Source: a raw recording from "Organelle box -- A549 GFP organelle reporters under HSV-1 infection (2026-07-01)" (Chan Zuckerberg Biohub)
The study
Live A549 human lung adenocarcinoma cells, each well carrying one GFP-tagged organelle marker, are filmed uninfected or with mCherry-tagged herpes simplex virus 1 (HSV-1) at MOI 3, on a spinning-disk confocal. The collection allows organelles to be compared with and without virus; this marker has 16 infected fields (well B1) and 9 uninfected fields (well A1).

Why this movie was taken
It is one infected field from well B1, not chosen for what it shows. Four panels of the same field: top left, GFP-tagged NPM1, a nucleolus marker (maximum projection, which may not span the whole cell depth); top right, label-free phase, one plane; bottom left, the virus's mCherry, which fills infected cells, one plane; bottom right, Hoechst (DNA), one plane. Seven frames, at 0, 3, 6, 9, 12, 15 and 18 h after virus was added; 0.351 µm per pixel. Contrast is fixed, fluorescence has gamma 0.7, and the brightest parts can saturate. Bleaching, drift and focus are not corrected. Cells can move, divide or detach unseen between frames. Fields of one well may overlap and are not independent replicates.

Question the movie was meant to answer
Do the NPM1 signal, the DNA stain, cell shape and the viral mCherry signal change over 18 h after virus is added, and if so when and in which cells?

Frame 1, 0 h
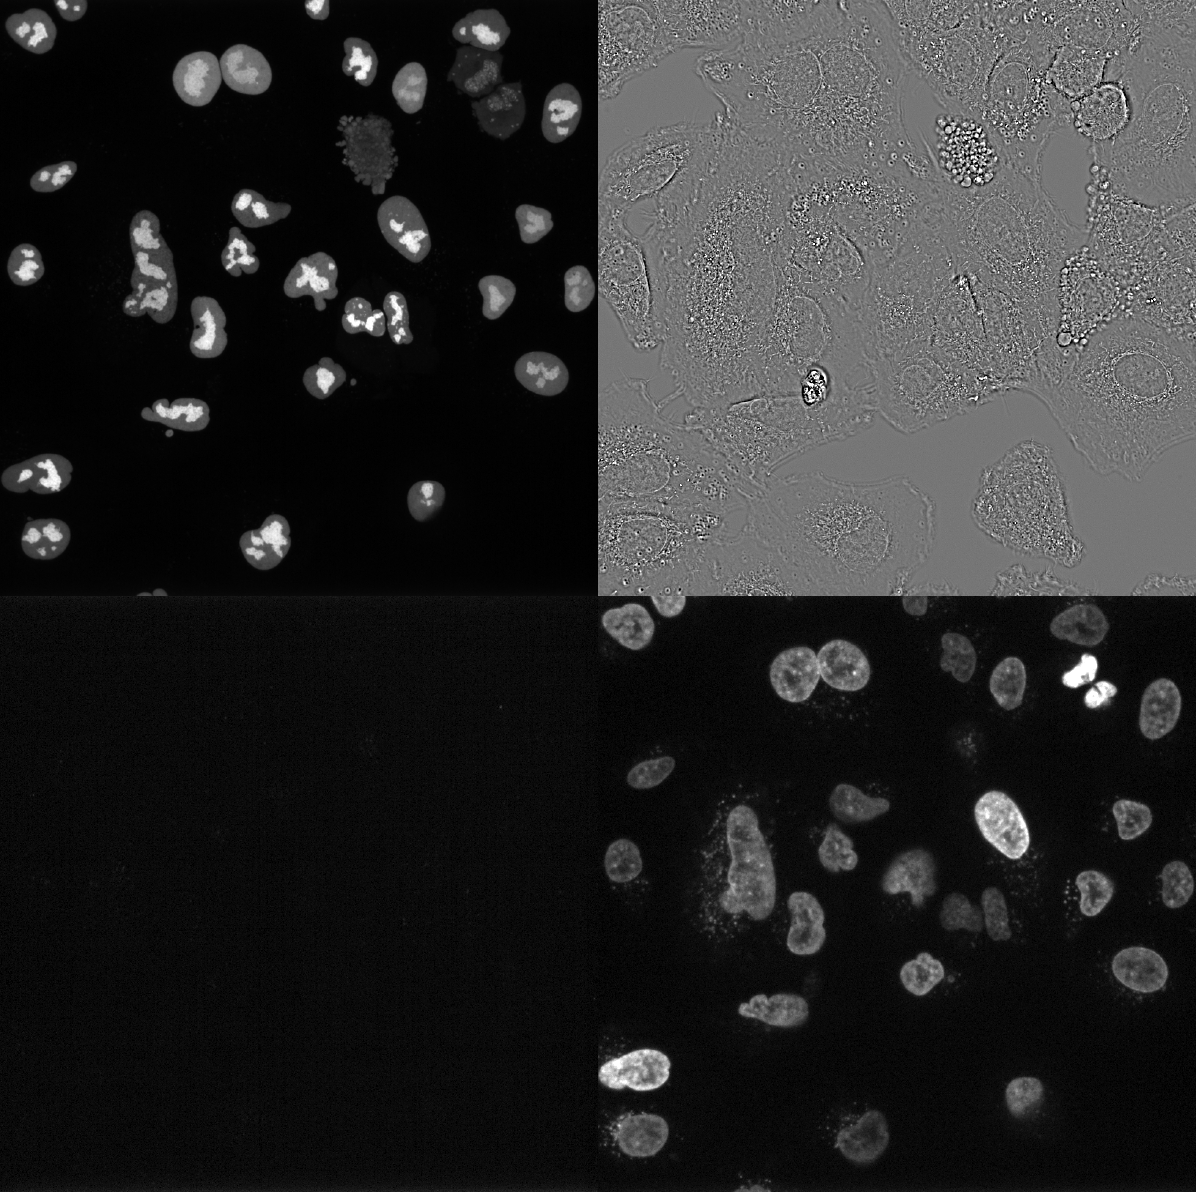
These are A549 lung carcinoma cells, spread flat in a patchy monolayer. In each nucleus, NPM1 concentrates in the outer granular layer of the nucleolus, where ribosomal subunits are assembled, and exchanges with a dilute nucleoplasmic pool. NPM1 retention there depends on RNA and on ongoing ribosome production, so its distribution reports on nucleolar state. HSV-1 delivers its genome into the nucleus, takes over RNA polymerase II and builds replication compartments that, in other work, push host chromatin outward and disturb nucleoli. The experiment asks whether and when that happens here, with mCherry marking cells that express viral genes.

At 0 h there is no detectable mCherry, as expected before viral expression, so this serves as the field's baseline. Most nuclei hold compact, often lobed NPM1 bodies, and Hoechst shows intact chromatin. Nuclear shape and NPM1 level already vary: one giant elongated nucleus contains several nucleoli, and a touching pair has weaker contrast between nucleoli and nucleoplasm. Two adjacent rounded cells have condensed DNA and NPM1 spread through the cell, probably daughters finishing mitosis, though early death is possible. A blebbed cell with diffuse signal and almost no DNA stain is probably dying. Such changes therefore predate any viral effect.

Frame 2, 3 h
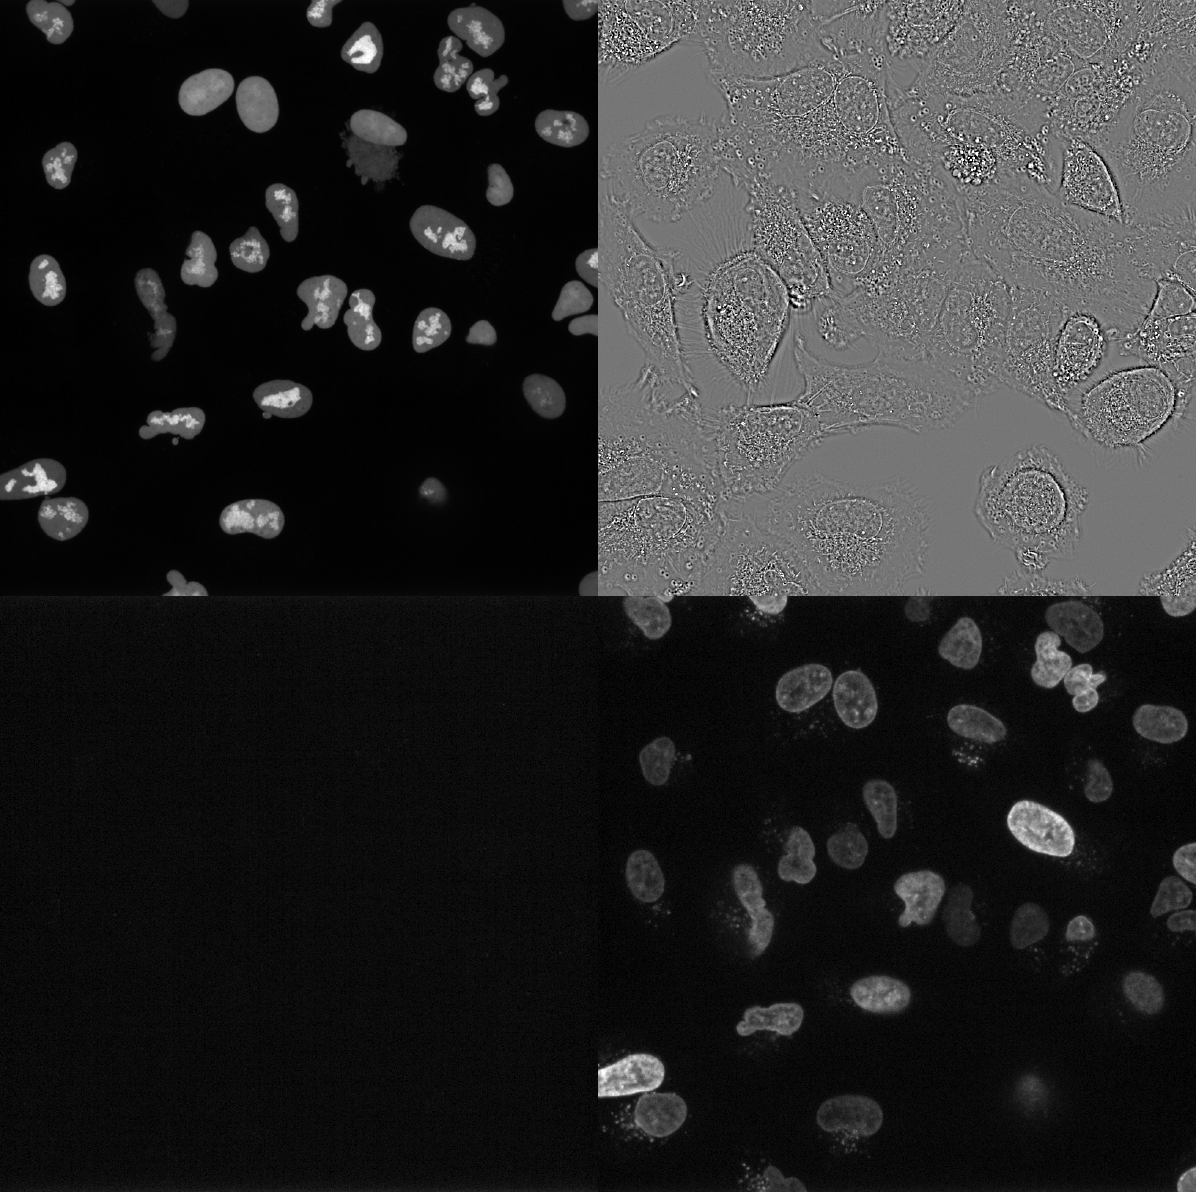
Many cells are moving NPM1 out of their nucleoli while mCherry is still undetectable. Bodies that were compact at 0 h are now dimmer, ragged and granular in many nuclei, and the typical ratio of nucleolar to nucleoplasmic NPM1 falls from about 4.0 to 2.7. The touching pair has lost nearly all nucleolar contrast, as have several small nuclei toward the right. Their nucleoplasm stays clearly labelled, which suggests redistribution; bleaching alone should dim both pools. A few nuclei keep bright, dense nucleoli, so the response is uneven.

Early viral proteins may already be disturbing the nucleolus before the mCherry reporter is visible; in other work HSV-1 UL24 is involved in NPM1 redistribution and is sufficient for it (PMC3019417). Imaging or Hoechst stress alone is a poor explanation, because three uninfected fields filmed the same way keep their ratio near 4 over these 3 h, weak-contrast nuclei included. Hoechst shows no widespread chromatin displacement, and some cells have contracted, leaving thick edges and retraction fibres.

The two rounded cells with condensed DNA are probably now the adjacent lobed nuclei with decondensed chromatin and re-formed nucleoli, supporting mitotic exit rather than death. The giant nucleus, if the same one, is narrower and has dimmer NPM1.

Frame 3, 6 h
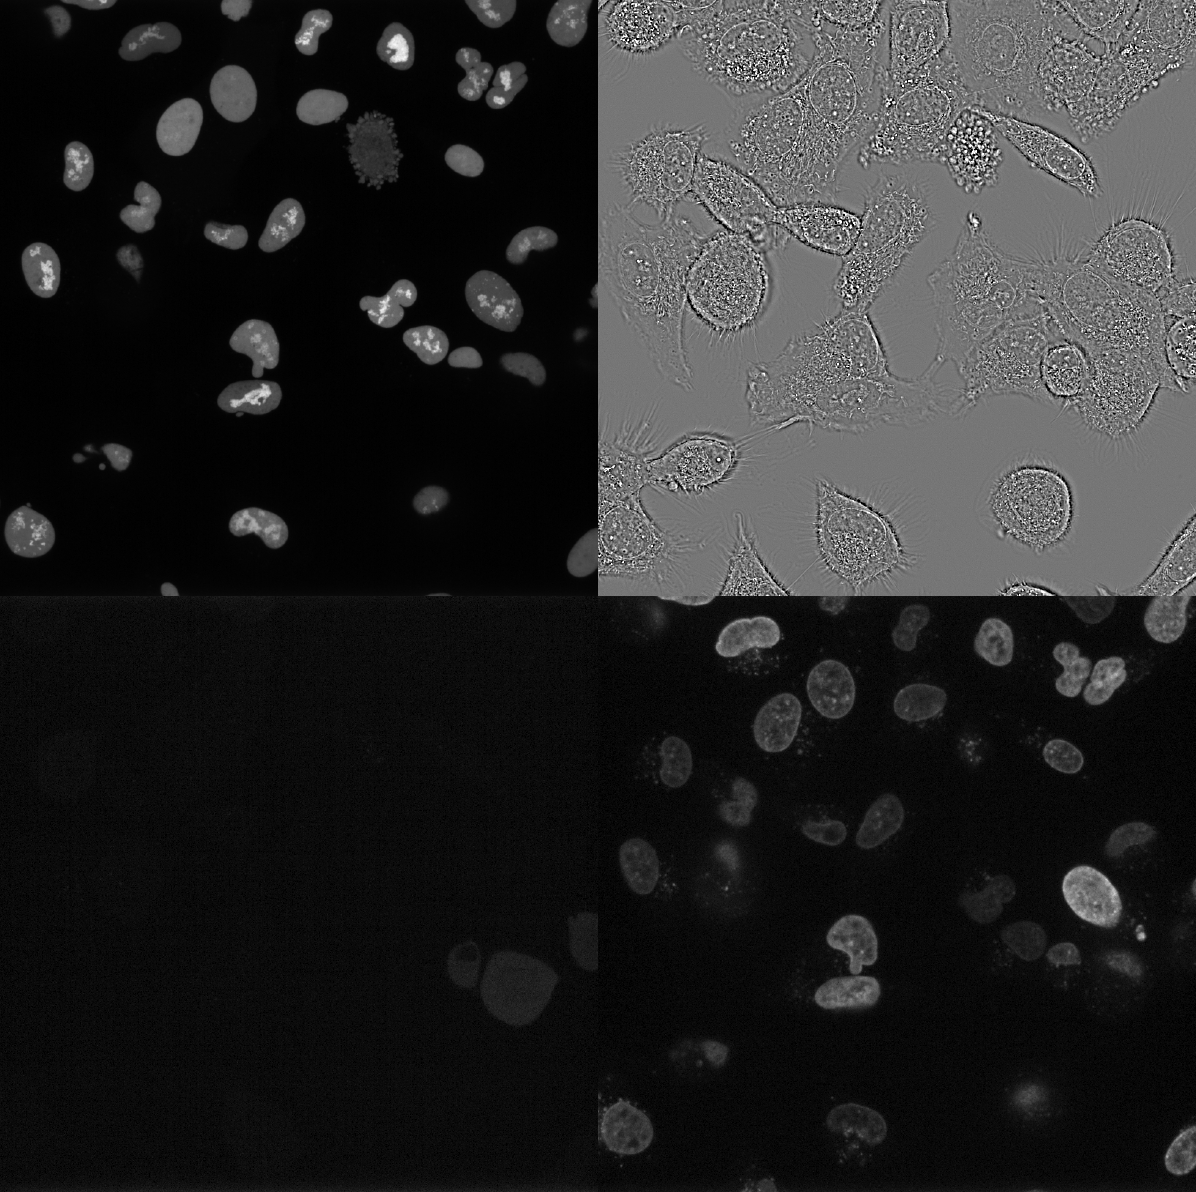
Viral gene expression has now become detectable, but clearly in only a few cells. Faint mCherry fills a broad cell and its small rounded neighbour, plus a third cell at the field edge; several others, including the cell with the kidney-shaped nucleus, sit barely above background. The neighbour's mCherry is weaker over its nucleus, and that nucleus had already lost nucleolar NPM1 contrast by 3 h. The broad cell's dim nucleus also lacks distinct nucleoli. In these two cells, viral expression and NPM1 release therefore coincide, consistent with disrupted nucleolar function but not proof of cause.

The match is incomplete: the touching pair is diffuse with at most a trace of mCherry, while the kidney-shaped nucleus keeps clear NPM1 bodies with a similar trace. Elsewhere, the large Hoechst-bright nucleus has broken its NPM1 bodies into smaller clumps and specks, while others keep compact nucleoli.

Many cells with little or no mCherry have also contracted, opening gaps and leaving retraction fibres, and the covered area falls from about 83% to 68% of the field. Uninfected cells filmed alike keep spreading over the same hours, so this contraction is probably an early effect of infection or of the inoculum rather than of imaging. Hoechst shows no clear viral-type chromatin displacement.

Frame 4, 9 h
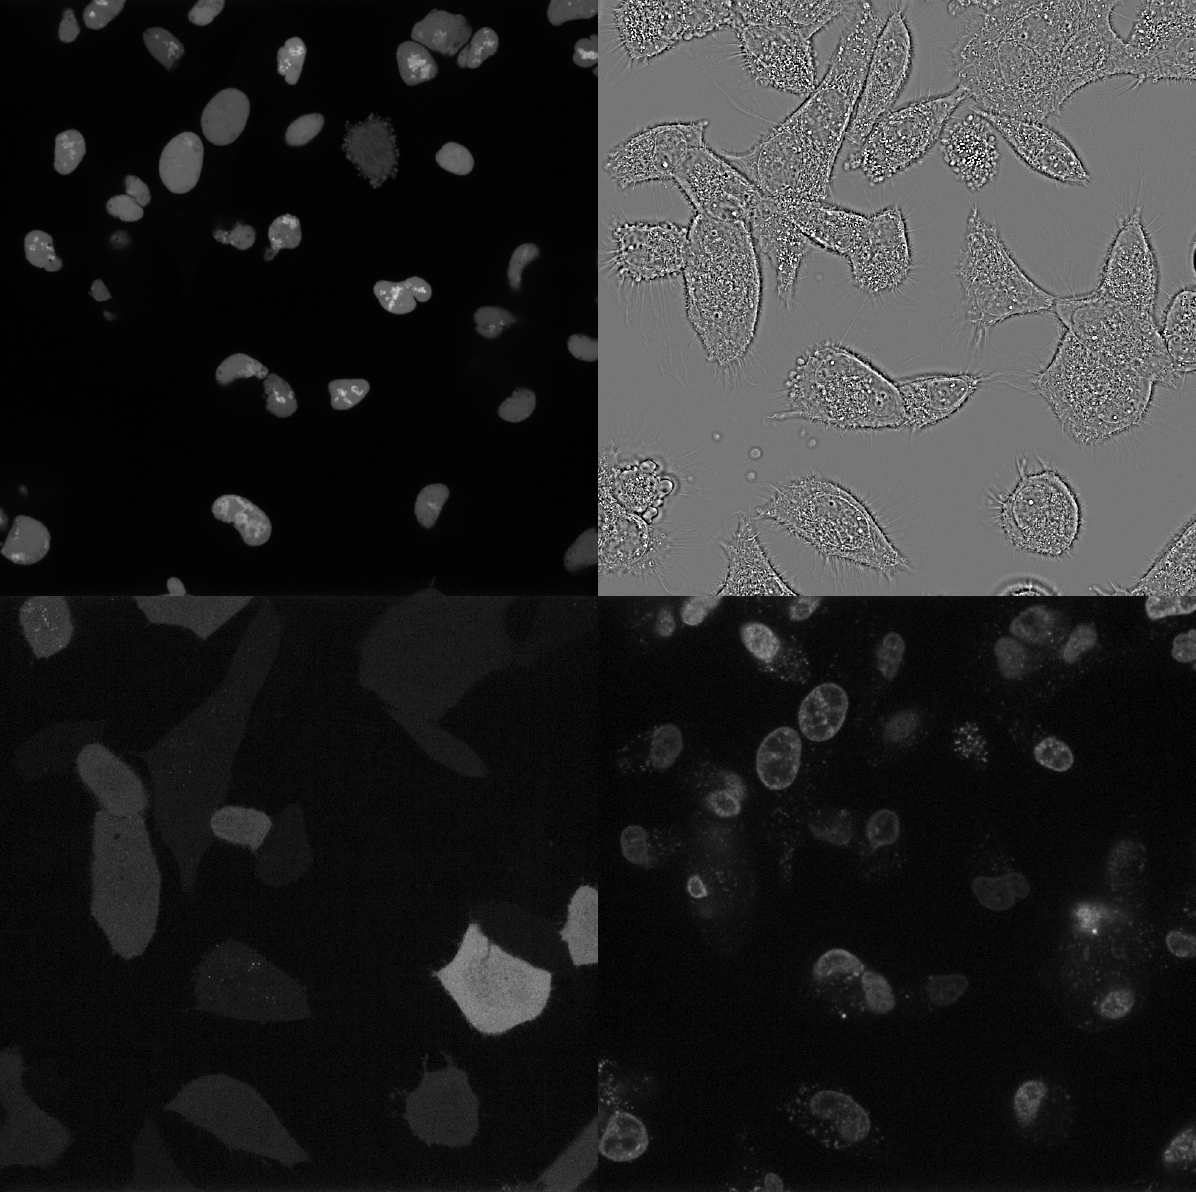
HSV-1 gene expression has now spread to most cells, with the early expressers running ahead: the broad cell and the field-edge cell that were faint at 6 h are now the brightest for mCherry, while many others show weak signal. The small rounded neighbour no longer has its own mCherry outline, so it may have merged with the broad cell or been covered by it. The range of mCherry probably reflects different start times or numbers of incoming genomes.

Chromatin is now reorganising too. In the touching pair, Hoechst forms a rim and coarse clumps around darker interiors while NPM1 stays almost uniform. The rounded nucleus at the lower left has a similar rim, and its scattered NPM1 granules have given way to a smooth pool with remnants at the edge. Expanding viral replication compartments would explain this, but are not labelled. The pair's cell now has faint mCherry, making viral involvement more plausible, although its weak nucleolar contrast predates infection.

At least three mCherry-negative cells, including the one with the lobed nucleus, keep distinct nucleoli, but an oval negative cell near the blebbed one has smooth NPM1 and a weakly positive cell with a kidney-shaped nucleus still has bodies; NPM1 release is not all-or-none with expression. Continued cell contraction widens the gaps, and one cell at the lower left is blebbing, probably dying.

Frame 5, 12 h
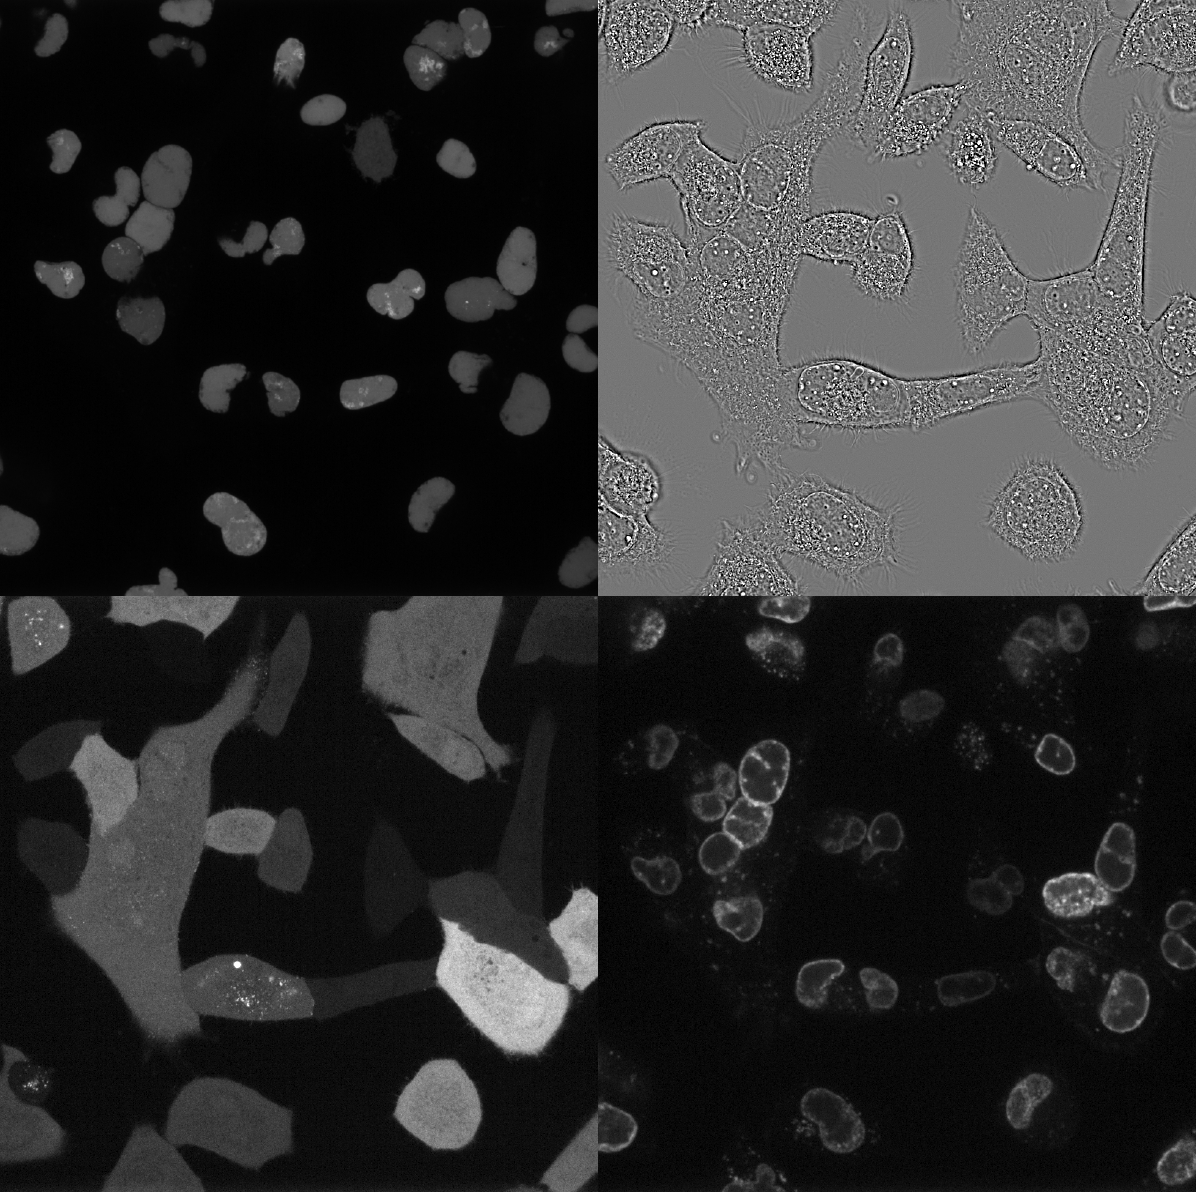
HSV-1 infection is now moving into a phase of widespread nuclear remodelling. mCherry rises sharply in most cells, and the lobed-nucleus cell that was negative at 9 h is now faintly positive. In many nuclei Hoechst marks a thin peripheral rim around dark interiors, and the touching pair also keeps bars of chromatin between its dark regions. Viral replication compartments probably fill these spaces and push chromatin outward.

Several nuclei on the right that looked small while their cells were contracted at 9 h broaden again as the cells flatten. The median nuclear area recovers from about 132 to 160 µm², still below 193 µm² at 0 h, so most of this is re-spreading. The kidney-shaped nucleus does enlarge beyond its earlier size, to about 330 µm².

NPM1 is now nearly uniform in most nuclei, and the kidney-shaped nucleus has lost much of its nucleolar contrast. The late, weak lobed nucleus keeps small NPM1 bodies, so nucleolar loss broadly follows infection progress, though not cell by cell.

The pair's cell now shares one continuous mCherry level with the region of its elongated neighbour, which was more than twice as bright and separate at 9 h. At least four nuclei lie within it. Glycoprotein-driven fusion is likely, but overlap or migration during the 3 h gap remains possible.

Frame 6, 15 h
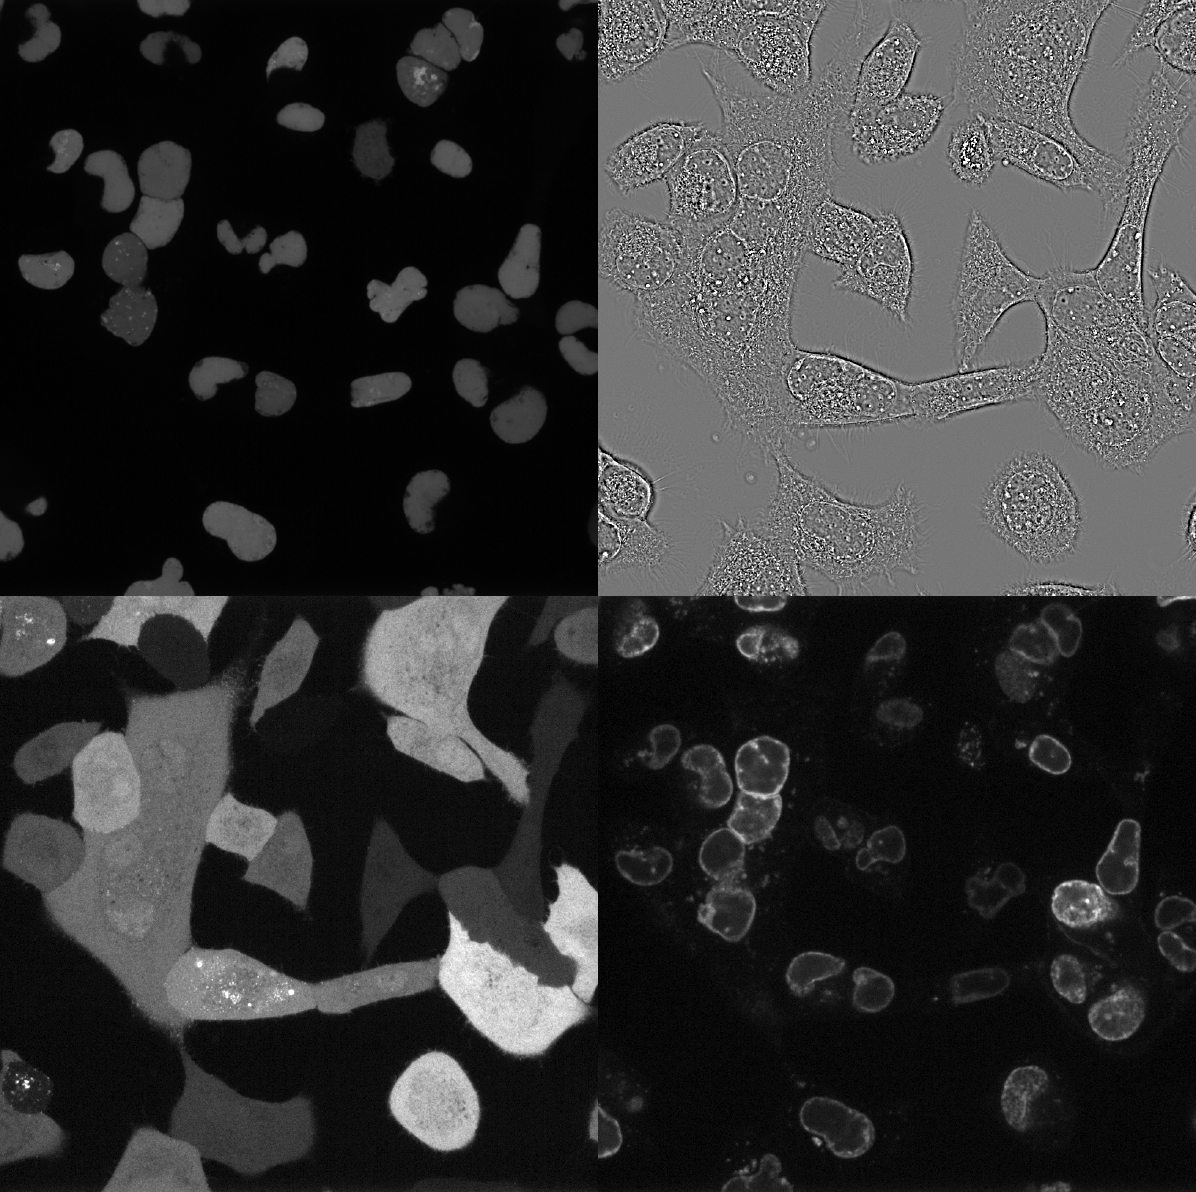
HSV-1 expression keeps climbing and late-starting cells are catching up: mCherry rises sharply in the granular elongated cell and its slender neighbour, and in the large cell at the upper right. NPM1 release advances with it. The bilobed nucleus near the bottom loses its remaining bodies and its Hoechst becomes a rim around a dark interior, although mCherry there stays weak.

The shared cell's four nuclei now form a touching chain in one mCherry-filled region, which strengthens the case for fusion. Its NPM1 levels still differ between nuclei, so the nuclear pools have not equalised. Sharp mCherry steps elsewhere, as beside the brightest cell, argue against general fusion.

One nucleus in the upper-right cluster keeps bright NPM1 bodies within a strongly positive region. It has lain in that evenly labelled region beside the same two nuclei since 9 h, so it is probably not a recent arrival. It may be responding more slowly than nuclei sharing its cytoplasm, or belong to an overlapping cell.

In the brightest cells, Hoechst looks mottled where rims were clearer at 12 h, possibly later chromatin remodelling, though a focal shift could contribute. There is no mass detachment.

